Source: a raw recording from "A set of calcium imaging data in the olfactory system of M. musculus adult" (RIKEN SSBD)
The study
The authors use in vivo two-photon GCaMP imaging in adult mice at several levels of the olfactory system, comparing activity during nasal airflow (natural breathing, artificial sniffing or continuous flow) and during odors at several dilutions.

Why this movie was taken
It is one trial of a series with different odors and periodic or continuous airflow; it was not chosen for what it shows. It films mitral/tufted cells of the olfactory bulb, probably their dendrites in glomeruli (inferred). GCaMP variant and genotype are not recorded. From file labels, the odor is guaiacol 1:1000 and airflow is periodic, one artificial sniff per 0.6 s. Stimulus times are not recorded; odor onset near 54 s is inferred from sampled trials of the series. Both panels show the same 509 x 24 µm strip, 0.66 µm per pixel. Top: fluorescence (gray). Bottom: dF/F against the 47-52 s mean, blurred 4 µm: black no change, red +30%, yellow +80%, white +150% or more, blue -25%, cyan -50%. 207 frames, 0.106 s apart, each averaging 3 scans, cover 47.0 to 68.8 s of a 76 s recording. Motion and bleaching are uncorrected, so shifts or dimming can also change color.

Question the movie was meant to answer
Does fluorescence in this strip change with the sniff cycle or around the inferred odor time, and if so where and when?

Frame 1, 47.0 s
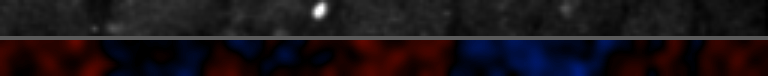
Mitral and tufted cells are the output neurons of the olfactory bulb. Each usually sends one apical dendrite into a single glomerulus, where it receives glutamate from sensory neurons that share one odorant receptor. Local interneurons, including periglomerular and granule cells, limit and time this output. GCaMP reports the calcium that enters as these cells depolarise and fire. Each inhalation normally delivers odor as a pulse, and in other work airflow alone can also drive some sensory neurons, probably through their mechanical sensitivity. Here artificial sniffs come every 0.6 s, or about six frames, so the trial can test for sniff-locked calcium and then for what guaiacol adds, probably from about 54 s.

At present the tissue is in its pre-odor state under airflow. Resting fluorescence is dim and diffuse, as expected of densely packed dendrites, with darker gaps that may separate glomeruli. One very bright body, about 10 µm across, could be a strongly labelled soma, but it is near its own baseline. Neighbouring territories roughly 60–100 µm wide, about glomerular size, lie slightly above or below their averages. This could reflect different sniff phases or spontaneous activity, but a single frame cannot separate these from noise or slight tissue movement.

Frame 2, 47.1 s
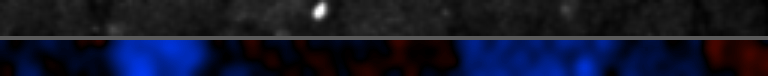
Calcium is falling in several territories at once, as expected if the mitral and tufted dendrites are between sniff-driven bursts of input. The strongest drop fills one patch about 60 µm wide, roughly one glomerulus, which goes from near its average to about 17% below it in 0.1 s. Its neighbours on both sides lose their slight elevation and end close to baseline. The broad territory on the far side of the bright body, already low, sinks to about 11% below, and the end beyond it remains slightly raised.

This patchiness, with fairly sharp borders, fits dendrites of one glomerulus sharing input and therefore rising and falling together, each glomerulus with its own sniff phase or strength. Active inhibition by local interneurons could add to the drop, but GCaMP cannot separate that from waning excitation. The bright body holds its position, which argues against a large sideways shift, although a small change in depth could still dim some patches. Only recurrence every 0.6 s would tie this to sniffing.

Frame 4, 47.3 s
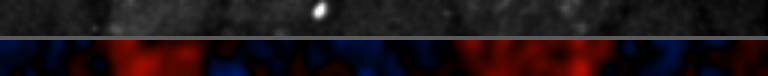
Mitral and tufted dendrites in two separate territories have just been excited almost together, most simply by a burst of sensory input arriving on the new sniff. The broad territory beyond the bright body, about 100 µm wide and perhaps one large glomerulus or two neighbours, turns first, recovering from 11% to about 6% below its average while the 60 µm patch still sinks to about 23% below. In the next frame the patch jumps to about 13% above average and the broad territory to about 10% above, with small bright spots that may be dendrites or somata.

A fast rise after a slower fall is what calcium entry during firing, followed by clearance, would produce. The roughly 170 µm between them stays near baseline and the bright body does not move, so a general shift in depth is an unlikely cause. Before the inferred odor time, this suggests that airflow drives some glomeruli strongly and others little, probably by receptor type. One rise cannot exclude spontaneous synchrony; the next is expected near 47.9 s.

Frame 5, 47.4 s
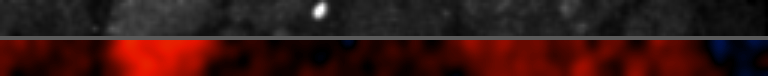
The sniff-like excitation is still building in the 60 µm patch, whose dendrites have gone from about 13% to 27% above average in 0.1 s. Continued firing would do this, and GCaMP's own lag behind calcium may stretch the rise. The broad territory beyond the bright body gains only a few percent, so its dendrites probably receive weaker input or are already near their peak, but the active zone now reaches some 60 µm further toward the end of the strip.

The tissue between the two, and the flank outside the patch, moves from slightly below to slightly above baseline. These glomeruli, quiet one frame ago, may be driven later and more weakly. In other work tufted cells depolarise earlier after inhalation than mitral cells (PMC7378796), so mixed cell types could contribute, as could out-of-focus light from active neighbours. The far end stays at or below baseline and the bright body holds still, so a uniform shift is unlikely.

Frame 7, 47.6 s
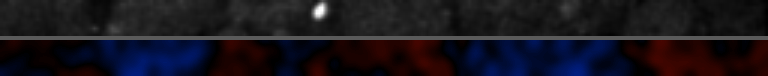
The burst of excitation has ended in the two early territories, and their dendrites are now clearing calcium between sniffs. The broad territory beyond the bright body falls first, near baseline after 0.1 s and about 6% below by 47.6 s. The 60 µm patch drops from 27% to 12% above average, then to about 8% below. Each step of this fall, 15-20 points, is about half its onset jump of 36 points, the asymmetry expected when calcium enters quickly during firing and is then cleared more slowly. Inhibition that ends the firing could still shape the fall.

The dendrites just past the bright body, and those beyond the broad territory, stay slightly raised while these fall. This strengthens the idea that glomeruli follow the same sniff with different delays, and argues against uniform dimming. The patch last fell through baseline about 0.6 s ago, a first hint of recurrence at the sniff interval, though one repeat does not prove it.

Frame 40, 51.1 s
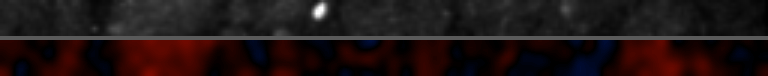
The mitral and tufted dendrites are still following airflow before the inferred odor time, and their excitation now looks locked to the sniff. The 60 µm patch climbs from about 24% below average at 50.8 s to about 14% above in one frame, peaks near 24% at 51.0 s and is down to 9% by 51.1 s. The matching peak came 3.6 s earlier, six sniff intervals, and the cycles between them recur every 0.6 s, which makes spontaneous synchrony unlikely.

The broad territory beyond the bright body rises with the patch or just ahead of it, while the dendrites beyond it follow about 0.1 s later and stay raised after it falls. The extra reach of the active zone at 47.4 s was therefore probably a separate, later glomerulus. The patch's fall is slower than its rise and flattens toward the trough, as in calcium clearance. The steady bright body and these delays argue against movement. The swing is the same size as in the first cycles, about 50 points, so airflow drive is steady.

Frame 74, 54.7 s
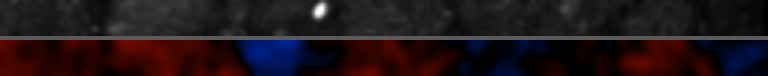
The mitral and tufted dendrites still follow each sniff with little change. The 60 µm patch swings from about 23% below average to 25% above and is back at 9% above by 54.7 s, and the broad territory keeps its swing of about 10% each way. Airflow drive therefore remains steady up to this point, with no clear response to guaiacol yet.

One territory, about 40 µm across between the patch and the bright body, has lapsed. It reached 8-13% above average at 51.8 and 52.3 s, then its peaks shrank from about 53 s, and it sits about 8% below while its neighbours brighten on the latest sniff. Its rhythm was irregular before this, and in sister trials under continuous airflow it fluctuates by a similar amount without any sniff cycle, so a spontaneous ebb in these dendrites fits at least as well as lateral inhibition or weaker airflow input. The decline began before the inferred odor time, so only persistence and repetition could credit it to guaiacol. The steady bright body and the stable neighbours argue against bleaching or a general movement.

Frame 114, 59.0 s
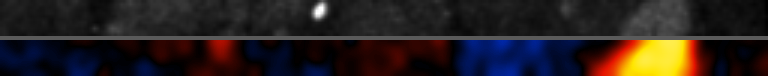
Guaiacol, or something with its inferred timing, has been strongly exciting one glomerulus since 54.9 s. It is the later-responding territory near the far end, about 50 µm across, where mitral and tufted dendrites jump from near baseline to about 70% above average in one frame and to about 150% in the next, slightly ahead of the next airflow-driven rise. They then peak at this level on every sniff and fall only to about 30-65% above before the next, so input is strong and calcium clearance incomplete.

The 60 µm patch is recruited too. Its peaks grow from 25% before odor to about 50-55% by 56.3 s, its troughs fill from 23% below average to about 15% below, and its active edge spreads toward the 40 µm territory. Both glomeruli rise about 0.06 s earlier in the sniff than before odor, keeping their small mutual delay; stronger input or the timing of the odor pulse could do this.

Elsewhere airflow responses shrink. The broad territory and the near end lose their peaks, and the 40 µm territory stays mostly 4-14% below average, briefly near baseline at 59.0 s. The dendrites just past the bright body dip about 10% at 55.6 s and recover, peaking later. Inhibition between glomeruli could do this; strong lateral inhibition is known but selective (PMC6367436). Weaker airflow input is also possible.

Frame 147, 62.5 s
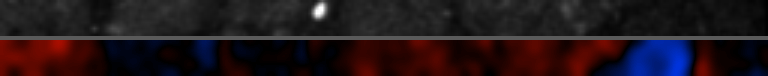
The odor-driven glomerulus near the far end has fallen silent after three more full sniff responses, the last peaking at 60.5 s. Its mitral and tufted dendrites drop through baseline at about 61.2 s and now stay 16-18% below average through a whole sniff, with little modulation. That is deeper than their pre-odor troughs of about 11%, so losing the airflow-driven peaks alone would not explain it. Guaiacol has probably ended, leaving adapted receptor neurons, feedback inhibition or after-hyperpolarisation. Odor offset is not recorded, but several territories changing on the same sniff favours an end of stimulus over adaptation during continuing odor.

Sniffing still reaches the tissue. On the sniff at 61.2 s the broad territory and the near end regain their peaks, at about 9-10% above average, and the dendrites just past the bright body follow within 0.1 s. The broad territory then swings from about 9% below to 14% above. This rules out bleaching as the main cause of the earlier loss and fits release from inhibition, or return of unmixed airflow drive.

The 60 µm patch weakens instead. Its peaks had already slipped from about 50% to 39% during the last odor sniffs, then fall to 15%, 5% and about 1% on successive sniffs, while its troughs return to about 24% below. The near end and the dendrites past the bright body still peak about 0.1 s after the broad territory.

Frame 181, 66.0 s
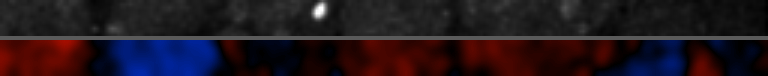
The 60 µm patch has now lost most of its response to the sniff: its mitral and tufted dendrites stay below average through the whole cycle, from about 30% below to 12% below, where at 62.4 s they still peaked at about average. Over these sniffs the peak has sunk by about 13 points and the trough by only about 6, so phasic drive has weakened; bleaching would lower both in proportion. The small rise still comes on time relative to the broad territory, so input arrives on schedule but excites less.

The odor-driven glomerulus stayed 16-22% below average with almost no rhythm until about 65 s, and its sniff modulation is now returning, from 22% below at 65.7 s to 6% below at 66.0 s. Both territories that gained calcium during the presumed odor are therefore depressed, while the broad territory, which lost its peak then, swings from about 10% below to 16% above. Receptor-neuron adaptation or presynaptic inhibition confined to odor-activated glomeruli would fit, probably outlasting guaiacol; in other work glomerular habituation after a longer, 30 s odor was traced to the receptor neurons (PMC4585128). The near end still peaks later, at about 11%, so airflow itself has not failed.

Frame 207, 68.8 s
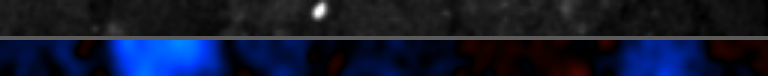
Sniff-driven input is returning to the odor-driven glomerulus near the far end, while the 60 µm patch stays depressed. Over the latest sniff, the mitral and tufted dendrites of the odor-driven glomerulus climb from about 20% below average to 3% below and sink back to 15% below, continuing the recovery seen at 66.0 s. Their peaks remain at 3-8% below on each sniff of this interval, so the rhythm has returned while the level stays low. They are highest at 68.4-68.5 s, just after the broad territory, in their usual order. This fits receptor neurons recovering from adaptation or easing presynaptic inhibition.

The patch still cycles only between about 30% and 13% below average, so whatever reduces its drive lasts to the end of the movie. The bright body and small spots keep their place and most keep their brightness, and neighbouring territories stay near baseline, so bleaching or focus drift is an unlikely main cause.

Elsewhere airflow timing holds: the broad territory peaks near 10% at 68.4 s, and the near end and the dendrites just past the bright body at 11-13% at 68.5 s. The 40 µm territory also rises late, to near baseline. By 68.8 s the broad territory is already rising again, on schedule.

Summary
Each mitral or tufted cell's apical dendrite usually samples one glomerulus, so dendrites sharing receptor input rise and fall together while local interneurons shape their output. From 47.0 to 54.8 s several territories followed the 0.6 s sniff with their own strength and delay. The 60 µm patch swung from about 24% below average to 25% above. The broad territory led it by about 0.05 s, and the far-end glomerulus lagged it by about 0.05 s, each with a swing of about 11% either way.

At 54.9 s the far-end glomerulus became strongly excited, with ten sniff-locked peaks near 150%, the last at 60.5 s. The patch was recruited too, its peaks doubling to about 50%. Meanwhile the broad territory and the near end lost their airflow peaks, and the 40 µm territory sat about 4-14% below average. The broad territory and near end recovered together on the sniff at 61.2 s. The far-end glomerulus then fell 16-22% below average, and its rhythm nearly vanished until about 65 s. The patch lost its peaks over several sniffs and stayed 13-30% below average to 68.8 s.

The 40 µm territory's lapse at 54.6 s precedes the odor response and lies within its spontaneous range. Its lasting dip during odor recurs in all four guaiacol trials examined.

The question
The movie answers the sniff part clearly. Fluorescence in several territories cycles every 0.6 s, for about thirteen cycles before odor. Two sister trials with continuous airflow show no such rhythm before odor, so the air pulses drive it. The steady bright body and glomerulus-specific delays argue against movement.

It answers the odor part well, though not completely. Two glomeruli are excited near the inferred onset, others lose airflow responses, and both effects end about 6 s later. A second periodic guaiacol trial repeats this pattern, and acetophenone gives a different one, so odor is the likely cause. Stimulus times remain unrecorded and no blank trial was available. The stated percentages include detector offset, so true fractional changes are larger.

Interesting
1. The odor-driven glomerulus falls below its pre-odor troughs. It does the same in continuous-airflow trials, where no airflow rhythm can be lost, so inhibition or lost tonic input is probable. The undershoot is clear, its cause uncertain. Imaging receptor-neuron axons, with and without GABA-B block, would separate presynaptic from postsynaptic causes.

2. The patch's lasting depression is probably mainly lost airflow drive. Its pre-odor troughs here match its resting brightness under continuous airflow, and afterwards the peaks collapse while the troughs sink only slightly. Under continuous airflow guaiacol drives it above 100%, and it returns to baseline instead of undershooting. Guaiacol may thus adapt the same receptor neurons that respond to airflow. Confidence is moderate; longer recordings and electrical stimulation of the olfactory nerve would test whether the loss is peripheral.

3. During odor both excited glomeruli rise about 0.06 s earlier in the sniff, while the broad territory's remaining rhythm comes about 0.05 s later. The second periodic guaiacol trial shows the same. Stronger input may advance firing, so timing could carry concentration, but the odor pulse may simply arrive earlier than the air pulse. Confidence is low to moderate, since the shift is about half a frame. Faster scans across guaiacol dilutions, with recorded flow, should show whether the advance is graded.

